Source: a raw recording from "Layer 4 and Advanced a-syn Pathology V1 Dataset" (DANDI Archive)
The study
Alpha-synuclein preformed fibrils, which seed Lewy-like aggregates, were injected into mouse primary visual cortex (V1). Neuronal calcium was then imaged there in vivo to follow layer 4 activity 3-6 months after injection and, in another mouse line, a later stage of pathology.

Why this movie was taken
It is one of many runs, with visual stimulation or spontaneous activity, collected to follow activity over time. This is a stimulation run (labelled DG, read as drifting gratings) in a live Scnn1a-Cre:GCaMP8s mouse, 5 months after injection; whether it received fibrils or was a control is not stated. GCaMP8s, mainly in layer 4 excitatory neurons, brightens when they fire; it does not label aggregates. Two-photon imaging of one plane. Left: fluorescence, fixed contrast. Right: dF/F in the same field, against each pixel's 30th percentile in this clip, black 0% to white +80%; fine speckle is noise and embossed edges are tissue motion. Imaged at 10 Hz, 4 raw frames averaged per movie frame (0.4 s apart), 0-59.6 s; an excerpt (raw frames 178-777 of 1500). Frames were rigidly aligned and smoothed; bleaching is uncorrected. Stimulus times and scale are not recorded; orientation may be rotated or mirrored.

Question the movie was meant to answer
Which labelled cells, if any, change in fluorescence during the run, when, and are changes shared or independent between cells?

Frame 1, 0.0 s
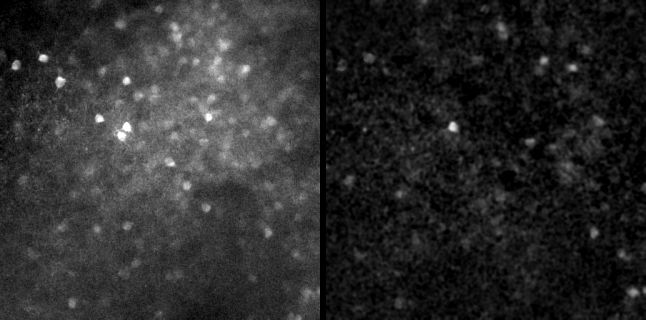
These are layer 4 excitatory neurons of mouse V1, the main cortical target of visual thalamic input, which they pass on chiefly to layer 2/3. When such a neuron spikes, voltage-gated channels admit calcium, GCaMP8s binds it and brightens within tens of milliseconds, then dims over a few hundred milliseconds or more as calcium is cleared. Drifting gratings normally drive each cell according to its receptive field and orientation preference, so the run tests who responds and whether neighbours fire together. In other work, alpha-synuclein aggregates disturb synapses and excitability, but this mouse's treatment is unknown and aggregates are unlabelled.

At this moment, activity is sparse. Of two touching bright somata near the centre-left of the labelled population, one is well above its own baseline while its partner is not, so proximity alone does not make them fire together. A few scattered cells are more weakly elevated. Several of the brightest neurons barely register in dF/F, so their brightness probably reflects indicator level or resting calcium rather than current firing. The diffuse haze between somata is probably neuropil and out-of-focus cells, and the dim patch below it may be a vessel's shadow. One frame cannot tell whether these elevations are rising, falling or grating-driven.

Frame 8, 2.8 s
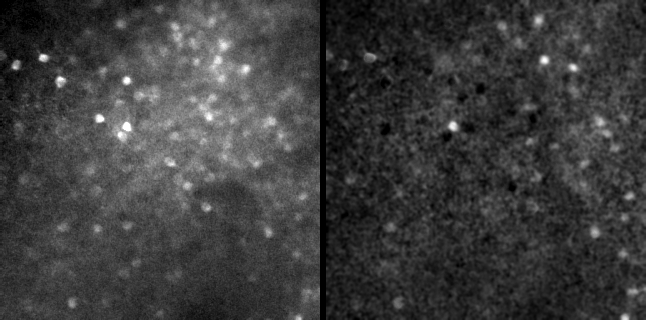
Individual layer 4 neurons are firing on their own schedules, with no population-wide burst of somatic activity. In the dense upper cluster, one neuron already slightly elevated climbs strongly by 1.6-2.0 s and stays high, suggesting sustained or repeated spiking, while its close neighbour holds a steadier elevation. A cell near the upper edge builds gradually from about 0.4 s to 2.0 s. One nearer the centre-right also builds to about 2.0 s and is fading by 2.8 s; a lower-left cell peaks around 1.6 s, then fades. Such staggering could reflect different tuning, but without stimulus times spontaneous firing fits equally well.

The active member of the touching pair dims by 2.4 s as calcium is cleared, then brightens again at 2.8 s by more than the surrounding tissue does, so renewed spiking is likely. Its partner, slightly raised at first, has meanwhile faded to baseline. At 2.8 s the diffuse neuropil signal rises by about 6% across the whole field without any loss of sharpness. Several somata, including the partner, now look dark mainly because they stay at baseline while their surroundings brighten. The rise could be activity in many axons and dendrites or out-of-focus cells; a pause in those somata is not shown.

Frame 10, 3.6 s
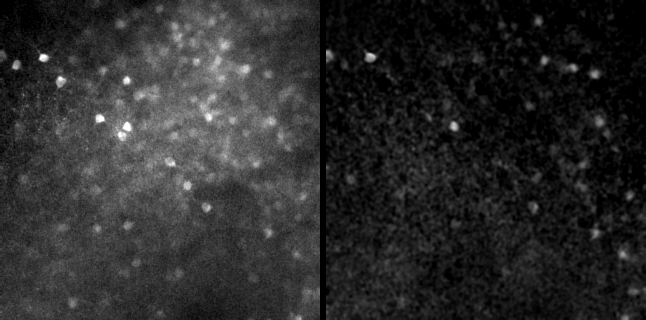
Somatic firing stays sparse and cell-specific while the field-wide neuropil signal subsides. Neuropil falls back by 3.6 s, most strongly around the upper cluster, and the dark somata lose their contrast with it; the partner in the touching pair does not brighten but stays at its baseline. The change therefore lies mainly in the neuropil, from less activity in many processes or out-of-focus cells, rather than in a pause and recovery of those somata.

Against that background, the active member of the pair stays elevated throughout, although it declines slowly, which supports real firing at 2.8 s. In the upper cluster, the strongly active neuron fades steadily, probably as its spiking slows and calcium clears, and its neighbour weakens too. Just beyond them, a previously quiet cell brightens at 3.2 s and is still elevated at 3.6 s, consistent with its own bout of firing. A bright upper-left neuron also rises slightly by 3.6 s as the neuropil around it falls, so new spiking is plausible.

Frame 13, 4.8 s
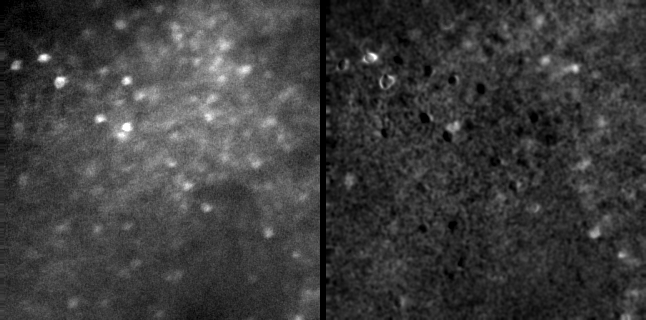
Layer 4 neurons continue to fire on separate schedules until about 4.4 s, when tissue movement obscures the readout. In the touching pair, the active cell fades by 4.0-4.4 s, probably as spiking slows and calcium clears. The bright upper-left neuron jumps to a peak at 4.0 s and weakens by 4.4 s while the tissue stays in focus and neuropil is low, as a brief spike burst would produce.

In the upper cluster, the cell that had just brightened weakens, while the persistently elevated neuron dips at 4.0 s and recovers by 4.4 s. Two lower-right neurons remain elevated, consistent with sustained or repeated firing.

At 4.8 s, diffuse signal rises by about 15%, fine detail blurs across the field, and many somata sit below baseline or gain bright-dark rims. Unlike the sharp-focus neuropil rise at 2.8 s, this points to a brain movement, probably partly axial. A real neuropil response could be hidden within it, but simultaneous silencing of those cells is unlikely.

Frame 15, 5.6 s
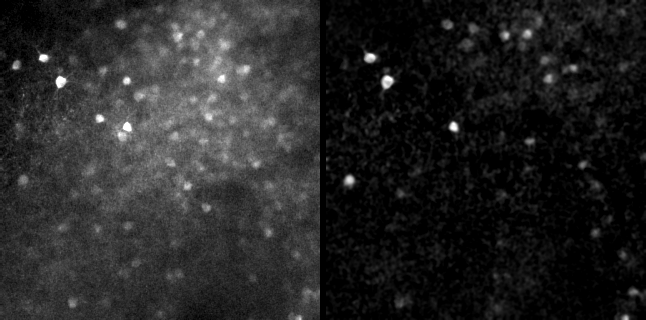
A scattered subset of layer 4 neurons fires almost together as the tissue comes back into focus, the clearest shared activity so far. By 5.2 s the bright upper-left neuron, a neighbour beside it, the active member of the touching pair, a lower-left cell and several cells near the upper edge are elevated; most stay so at 5.6 s. The touching partner stays at or below its own baseline, so selectivity persists. One upper-cluster cell builds through 5.6 s, while a centre-right cell is already weakening.

The dendrites of the larger upper-left neuron stand out at 5.2 s and lose about half their signal by 5.6 s, while its soma still looks bright. Back-propagating spikes probably loaded them with calcium, which thin processes clear faster than a soma; however, the soma is at the top of the display scale, so its own early decline could be hidden, and refocusing could contribute.

Neuropil signal falls broadly as fine detail returns, supporting axial movement at 4.8 s. The coincidence could reflect a grating or, since it follows movement, arousal; stimulus and behaviour records would be needed to tell.

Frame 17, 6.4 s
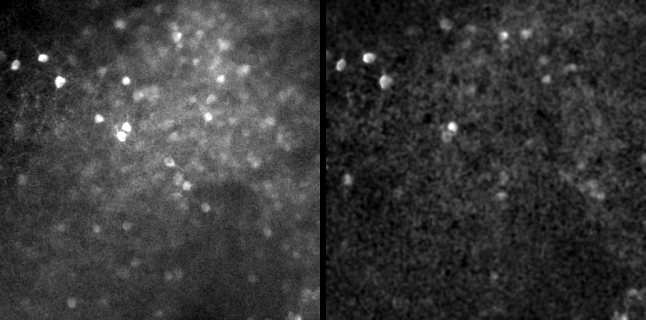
The burst of shared firing breaks up as layer 4 neurons leave it at different times, so the cells shared an onset more than a common duration. By 6.0 s, the larger upper-left neuron has dimmed sharply, yet the neighbour that started with it brightens again and is higher still at 6.4 s, consistent with renewed spiking; the lower-left cell and the active member of the touching pair stay bright. The lower-left cell then fades by 6.4 s, and the centre-right cell sinks toward the background. These staggered courses probably reflect spiking ending at different times, followed by calcium clearance.

At 6.4 s, neuropil signal rises broadly, the touching partner and a far-left soma brighten abruptly, and several other somata sharpen. This probably includes another axial shift, now bringing these cells into focus, although simultaneous firing or a neuropil response cannot be excluded.

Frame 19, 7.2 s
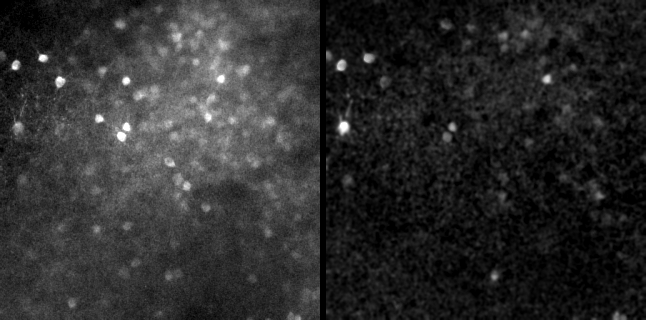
A previously quiet layer 4 neuron at the far left fires strongly after the shared bout, and its timing is its own. Its soma is barely distinguishable at 6.4 s, jumps by 6.8 s and stays high at 7.2 s, with a dendrite visible above it. This probably reflects a burst of spikes that also carried calcium into the dendrite. Focus alone is an unlikely cause, because nearby cells do not jump with it.

Other cells take separate courses. One upper-cluster neuron builds steadily to 7.2 s and a lower-central one brightens more weakly, while the larger upper-left neuron, the lower-left cell, the upper-edge cells and the active member of the touching pair fade as calcium clears.

Neuropil signal is still raised at 6.8 s, mainly on the right, then falls broadly by 7.2 s, from reduced neuropil activity, refocusing or both. The far-left soma that brightened abruptly at 6.4 s rises further despite this fall, so firing probably contributed. The touching partner stays only modestly elevated, which leaves its cause unresolved.

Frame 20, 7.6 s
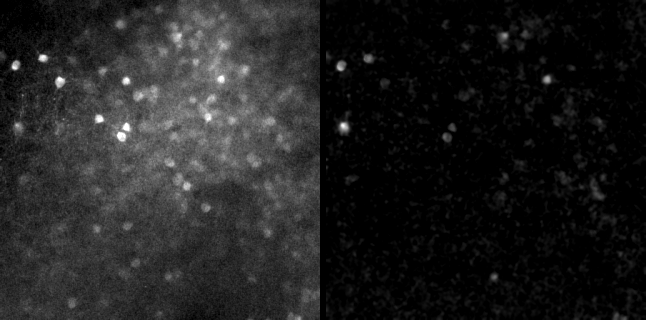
The layer 4 population is mostly winding down, with cells still out of step. The far-left neuron that fired late remains strongly active, but its soma has begun to dim and its dendrite has nearly vanished from dF/F. This fits spiking slowing while the thin process clears calcium first, although a change of focus could also hide the dendrite. The two bright upper-left cells and the lower-central neuron also weaken, and the upper-cluster neuron slips slightly from its peak.

In the touching pair, the active member drops to or below its partner's level while the partner holds roughly steady, so their signals still run separately. One upper-edge neuron instead brightens, probably with renewed spiking.

Neuropil signal drops again across much of the field, but faint, blurred elevations appear at the right, and a central soma loses contrast. Another small focal shift probably contributes, so the weaker changes are not secure evidence of firing.

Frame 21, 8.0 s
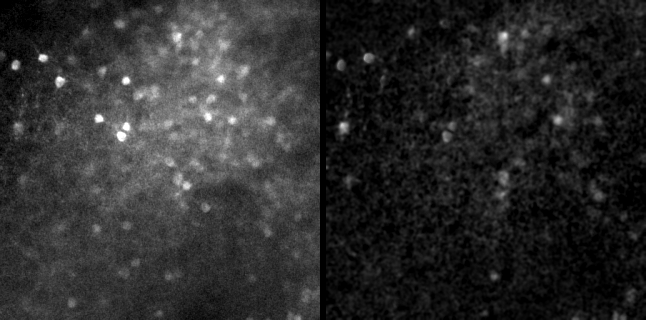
A centre-right layer 4 neuron has probably begun a new bout of firing while the upper-cluster neuron winds down, so activity passes between cells rather than rising in all of them together. The first, barely raised at 7.6 s, becomes a compact bright soma in both fluorescence and dF/F, while a bright neighbour beside it does not jump. The upper-cluster neuron instead fades clearly, as expected when spiking slows and calcium clears. The far-left neuron also weakens but remains elevated, and the active upper-edge neuron stays bright.

Neuropil signal rises broadly at the same time, and the touching pair and upper-left somata gain uneven edges, pointing to another small tissue movement. Weaker rises in two somata just above the dim patch could therefore come from refocusing, and the pair's small changes say little about firing. The upper-cluster neuron's decline against rising neuropil is more secure, although a focal shift could contribute. A real neuropil response remains possible.

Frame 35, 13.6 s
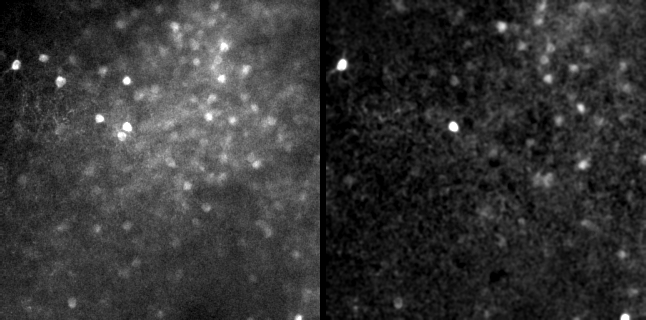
Strong firing passes from one layer 4 neuron to another on separate, seconds-long schedules. The centre-right cell peaks near 8.8 s, stays high through 10.8 s, then declines to a weak elevation by 13.6 s. That is longer than one calcium transient usually lasts, so it probably spiked repeatedly. In the touching pair, the member dimmer in fluorescence at 8.0 s rises at 11.6 s and is intensely active by 12.8-13.6 s, while the soma against it dims, again showing independence.

The two upper-left neurons partly alternate: the outer is strong at 10.0 and 13.6 s, the inner higher at 11.6-12.8 s. Different tuning could explain this, but fine processes sharpen nearby at 13.6 s, so focal shifts may exaggerate it.

At 13.6 s several upper-cluster cells and another at the right rise alongside neuropil. A cell above the centre-right neuron was already active at 12.8 s, so not all of these onsets are shared. Whether a grating or movement contributed is unresolved.

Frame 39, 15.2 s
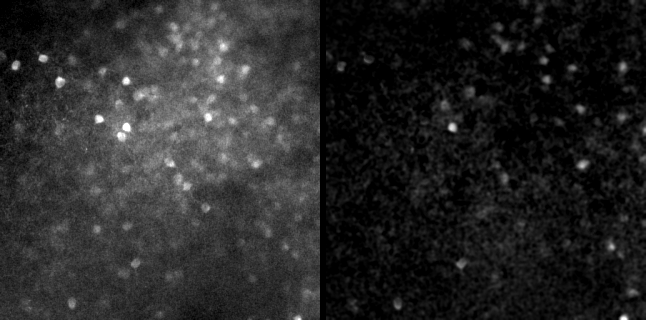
The layer 4 population winds down unevenly, with each strongly active neuron leaving on its own schedule. The outer upper-left neuron stays intense through 14.4 s, halves by 14.8 s and is only weakly elevated by 15.2 s, whereas the active member of the touching pair fades more gradually and is still elevated at 15.2 s. Spiking probably stopped abruptly in the first and tapered in the second, letting calcium clear at different rates, though a focal shift could steepen the first drop. A right-hand neuron stays well elevated throughout, consistent with continued spiking, and several upper-cluster cells persist weakly as the neuropil fades around them.

Two other cells join late: one toward the lower right appears at 14.4 s and peaks at 14.8 s, and one at the right edge climbs slowly from 14.0 to 15.2 s. A lower-central soma becomes distinct only at 15.2 s. Two somata near the dim patch sharpen from 14.4 s while adjacent blurred ones fade, indicating a changed focal plane. The abrupt late appearances are therefore less secure as firing than the right-edge cell's gradual rise.

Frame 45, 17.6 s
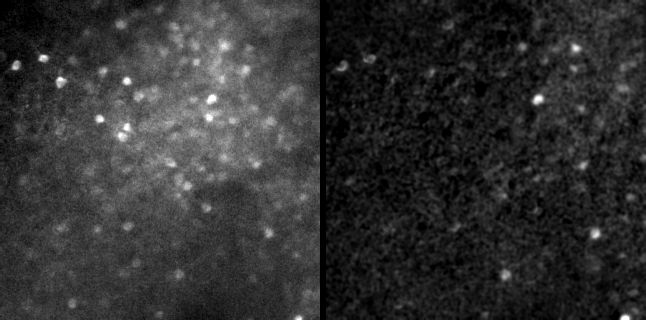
Firing passes to a new set of layer 4 neurons as the previous set fades. A centre-right neuron, just beside a steadily bright soma, is weak at 16.0 s, climbs through 16.4 s and is intense from 16.8 to 17.6 s. An upper-right neuron rises alongside it and also stays high. Both hold as the neuropil falls at 16.8 s and rises again by 17.6 s, so sustained or repeated spiking explains them better than background changes. Their near-shared onset could reflect common input, but the bright soma beside the first barely changes.

Meanwhile, the active member of the touching pair sinks into the background by 16.4 s, upper-cluster cells fade, and the strong right-hand neuron weakens more slowly after 16.4 s, as expected when spiking slows and calcium clears.

A lower-right soma, present from 16.0 s, strengthens at 17.6 s, just as a lower-central one appears. The upper-left somata have crescent-shaped edges, a sign of tissue movement, so these two late rises are less secure.

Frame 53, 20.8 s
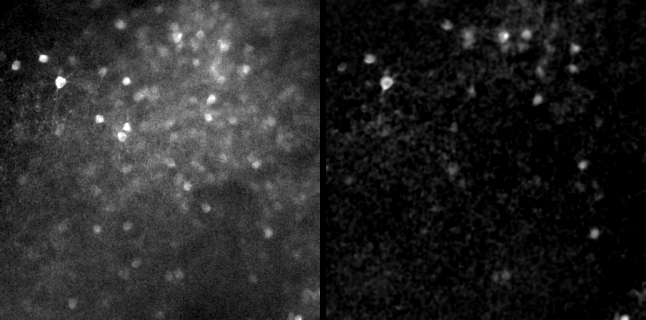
Strong layer 4 firing spreads to the upper-left group, one cell after another, while several cells on the right keep up long bouts. The centre-right neuron stays intense at 18.0 s, then fades from 18.8 s to a moderate plateau, probably as its spiking slows and calcium clears. An upper-right neuron and a lower-right one stay strong to 20.4 s, far longer than one transient, so they were probably spiking repeatedly; this includes the lower-right rise I called less secure at 17.6 s. One upper-left neuron has jumped by 18.8 s and declines by 20.8 s, while another just beside it stays quiet until 20.4 s and is intense at 20.8 s, its descending dendrite visible. This probably reflects a spike burst that spread calcium into the dendrite.

A soma below it appears with branching dendrites at 20.4 s and nearly vanishes by 20.8 s. That is very fast for somatic calcium clearance, so a brief pass through focus probably contributes.

In the upper cluster, two cells build to 19.6 s and weaken, then others begin to rise at 20.4 s and are strong together at 20.8 s. Neuropil falls sharply then, so their joint onset could be shared drive, but tissue movement may exaggerate it.

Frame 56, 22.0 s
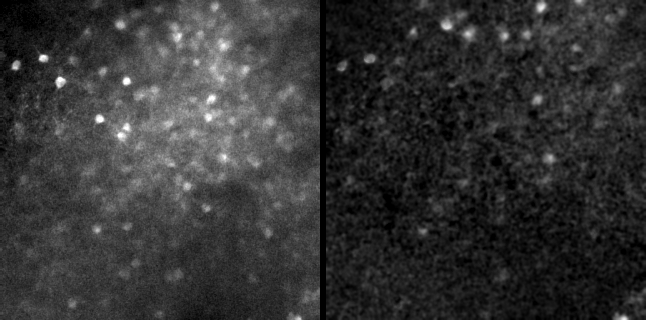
Layer 4 firing shifts toward the upper edge as the previous set fades, still without a population-wide burst. The upper-left neuron that was intense at 20.8 s falls to a weak elevation by 21.2 s, and its descending dendrite disappears from dF/F. GCaMP8s can dim this quickly after a brief spike burst, though a focal shift may steepen the drop. Two right-hand neurons fade over about a second, consistent with calcium clearance.

In the upper cluster, two cells that rose at 20.8 s stay bright at 21.2 s while neuropil drops further, which strengthens the case that they were firing; they then weaken slowly. An upper-edge neuron appears at 21.6 s and intensifies by 22.0 s, and another to its left builds alongside it, probably with new spiking.

Neuropil rises broadly by 22.0 s as the touching pair dims in fluorescence, suggesting axial movement. A compact soma above the dim patch appears only then, so its firing is less secure.

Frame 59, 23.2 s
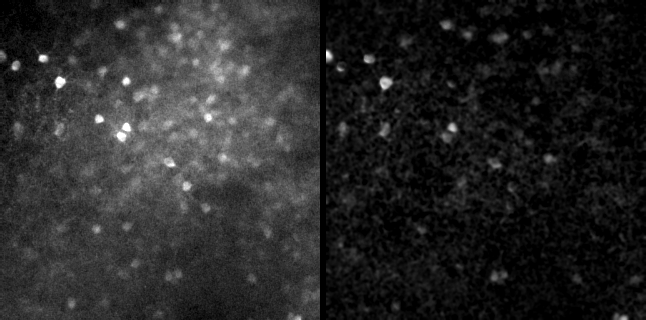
Layer 4 firing moves back to the upper-left group and the touching pair as the upper-edge neurons decline on separate schedules. The largest upper-left soma jumps at 22.8 s and stays bright at 23.2 s, and one member of the touching pair rises with it and holds while its partner is only weakly elevated. Both rises follow tissue movement, shown by crescent-shaped rims at 22.4 s, so refocusing probably contributes. Yet nearby somata rise much less, which suggests new spiking, with arousal or shared input possible.

The compact soma above the dim patch brightens further at 22.4 s and outlasts the broad neuropil fall at 23.2 s, making the firing I doubted earlier more likely. An upper-edge neuron fades within about 0.8 s, while others weaken more slowly, consistent with calcium clearance.

A soma at the far-left margin and a sharply outlined central one become prominent only as focus returns, so their firing is less secure.

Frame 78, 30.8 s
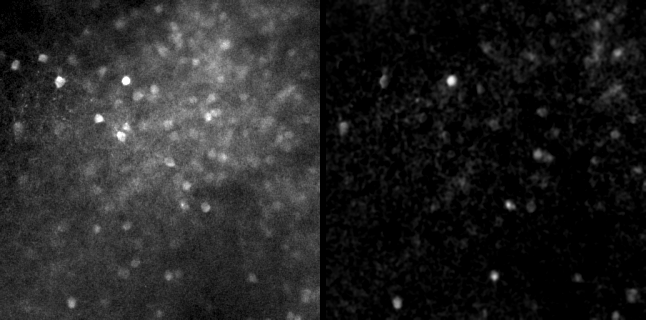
Layer 4 firing thins out abruptly while the tissue moves, then rebuilds cell by cell to a broad overlap at 27.2 s. Between 23.6 and 25.2 s the field repeatedly blurs, neuropil drops, and many right-hand cells that had been raised fall to baseline together, so a changed focal plane probably explains much of that joint loss. Through it, strong activity in the touching pair switches from one member to the other by 24.4 s; that second member fires again at 26.8-27.2 s.

The overlap is built from separate starts. A lower-right neuron is rising by 24.8 s and stays intense to 27.2 s before declining over several seconds; a far-left neuron and one right of the upper-left group follow by 26.4 s, a soma below the dim patch and a right-edge cell by 26.8 s, and the largest upper-left neuron only at 27.2 s. Such staggering needs no common trigger. The upper-left neuron's dendrites stand out at 27.2 s and mostly fade by 27.6 s, fitting spike-driven calcium that thin processes clear faster, though its soma is too bright for the scale to show its own early decline.

A persistently bright neuron right of the upper-left group, near baseline at 28.4 s, is intense at 29.6 s and still high at 30.8 s, so high resting fluorescence did not mean it was unresponsive.

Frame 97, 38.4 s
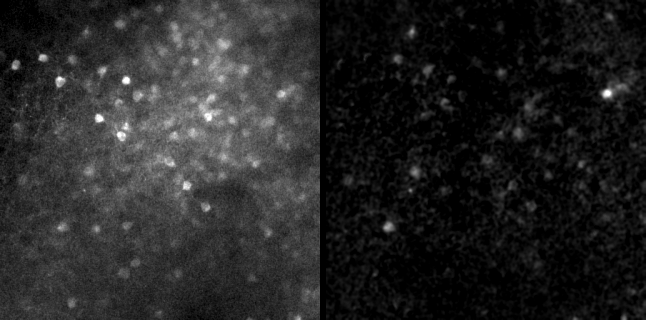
The layer 4 population passes through one of its quietest moments near 36.0 s, between two sets of active neurons. By 32.0 s, two adjacent right-hand neurons, a centre-right cell and a pair beneath it have all risen, while the lower cells active at 30.8 s fade. The right-hand neurons stay strong at 33.2 s as the neuropil drops sharply, so they were probably spiking. The persistently bright neuron right of the upper-left group remains intense through 34.4 s, then weakens.

At 36.0 s few somata exceed baseline. Neuropil is low too, but several cells stood out against similarly low neuropil at 33.2 s, so this is probably a real lull, perhaps between stimuli or at low arousal.

Activity then resumes in other cells. Two near the dim patch are up at 37.2 s and fade, while a lower-left neuron strengthens to 38.4 s. One of the adjacent right-hand neurons is then intense again with its neighbour only weak, so their earlier joint firing was not fixed coupling. Crescent rims at 37.2 s make weaker rises less secure.

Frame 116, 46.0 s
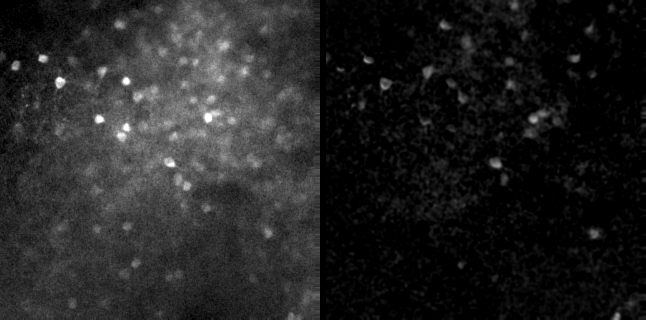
Layer 4 firing keeps passing between scattered neurons, with no population-wide burst. The right-hand neuron fades by 40.8 s, while a soma beside the dim patch is intense at 39.6 s and has fallen back by 40.8 s, as a brief spike burst would produce. A lower-left neuron, different from the one active at 38.4 s, and a far-left neuron are then strong. The far-left soma is still bright at 42.4 s, but it too is weak by 43.6 s.

At 42.4 s the field blurs with little change in neuropil and upper-left somata show crescent rims, so movement probably hides real changes there. Once focus returns, a lower-central neuron is raised from 42.8 s and an upper-left neuron is strong from 43.2 to 44.4 s; both outlast the blur, which favours firing.

A lower-right neuron is strong at 43.6-45.2 s, then weakens. A central soma just above the dim patch rises by 44.8 s and holds at 46.0 s although neuropil to its right is low, which supports real spiking. The previously steady, bright centre-right soma climbs gradually from 44.0 to 46.0 s. Because the rise is progressive and spans sharply focused frames, repeated spiking explains it better than refocusing, showing that this bright cell can respond.

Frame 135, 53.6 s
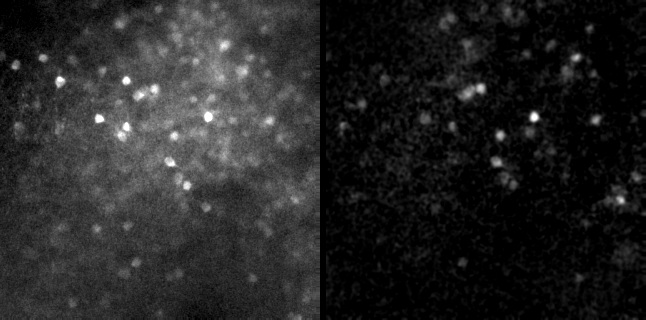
A widely scattered group of layer 4 neurons begins firing nearly together between about 48.0 and 49.2 s, the clearest shared onset in the clip so far. A far-left cell, one right of the upper-left group, an upper-cluster cell and two on the right rise by 48.4-48.8 s; a lower-central neuron, one below the dim patch and another on the left follow by 49.2 s. About 14 of 83 responsive cells followed join, against about five expected from unrelated schedules. The field blurs at 47.2-47.6 s, but these cells were quiet in the focused frames before it, so refocusing alone is unlikely. A grating or arousal could supply the common drive.

The cells leave separately. The far-left soma weakens by 49.6 s and rises again, suggesting two bursts; the lower-central neuron stays strong to 51.2 s; the neuron right of the upper-left group peaks at 50.0-51.2 s and is still raised at 53.6 s, when its neighbour joins late. The bright centre-right soma dips near 50.0 s, then is intense from 52.4 s, probably with renewed spiking.

In the touching pair, one member jumps at 52.0 s while its partner stays at baseline, again showing independence. Two central somata rise by 52.8-53.2 s and remain up, while the largest upper-left neuron, raised at 52.4 s, has weakened. Grating drive remains untestable.

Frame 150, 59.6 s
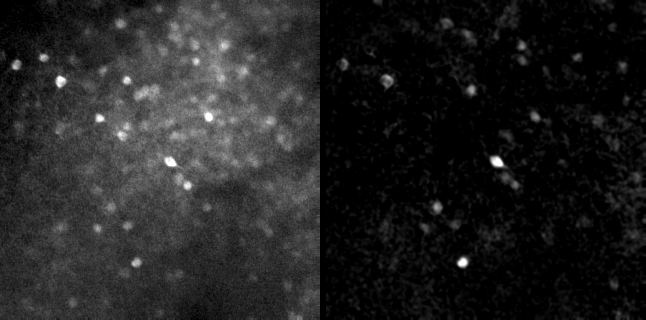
Layer 4 activity thins out as one overlapping set of neurons winds down, then two cells fire strongly on separate schedules. The bright centre-right soma stays intense through about 57.2 s and has faded to a weak elevation by 58.4 s, as tapering spikes and calcium clearance would produce. Right of the upper-left group, the neuron that had fired since 48.4 s dims first, by 55.6-56.4 s, while the neighbour that joined late stays raised to 58.0 s; a soma between them is then modestly elevated. Two adjacent cells beside the dim patch are up together from 54.8 s and fade by 57.6 s, although one flickers between.

The lower-central neuron jumps at 58.4 s and is stronger by 59.2 s. The central soma above the dim patch, near baseline at 58.4 s, climbs over the next three frames to become intense at 59.6 s. This stepwise rise probably reflects a new spike burst; the weakly raised cells beside it do not jump with it, so a shift of focus is an unlikely cause.

Crescent rims in the upper-left somata at 58.4 s make their later rise insecure. Across the clip, firing is mostly cell-specific, with occasional partly shared onsets.

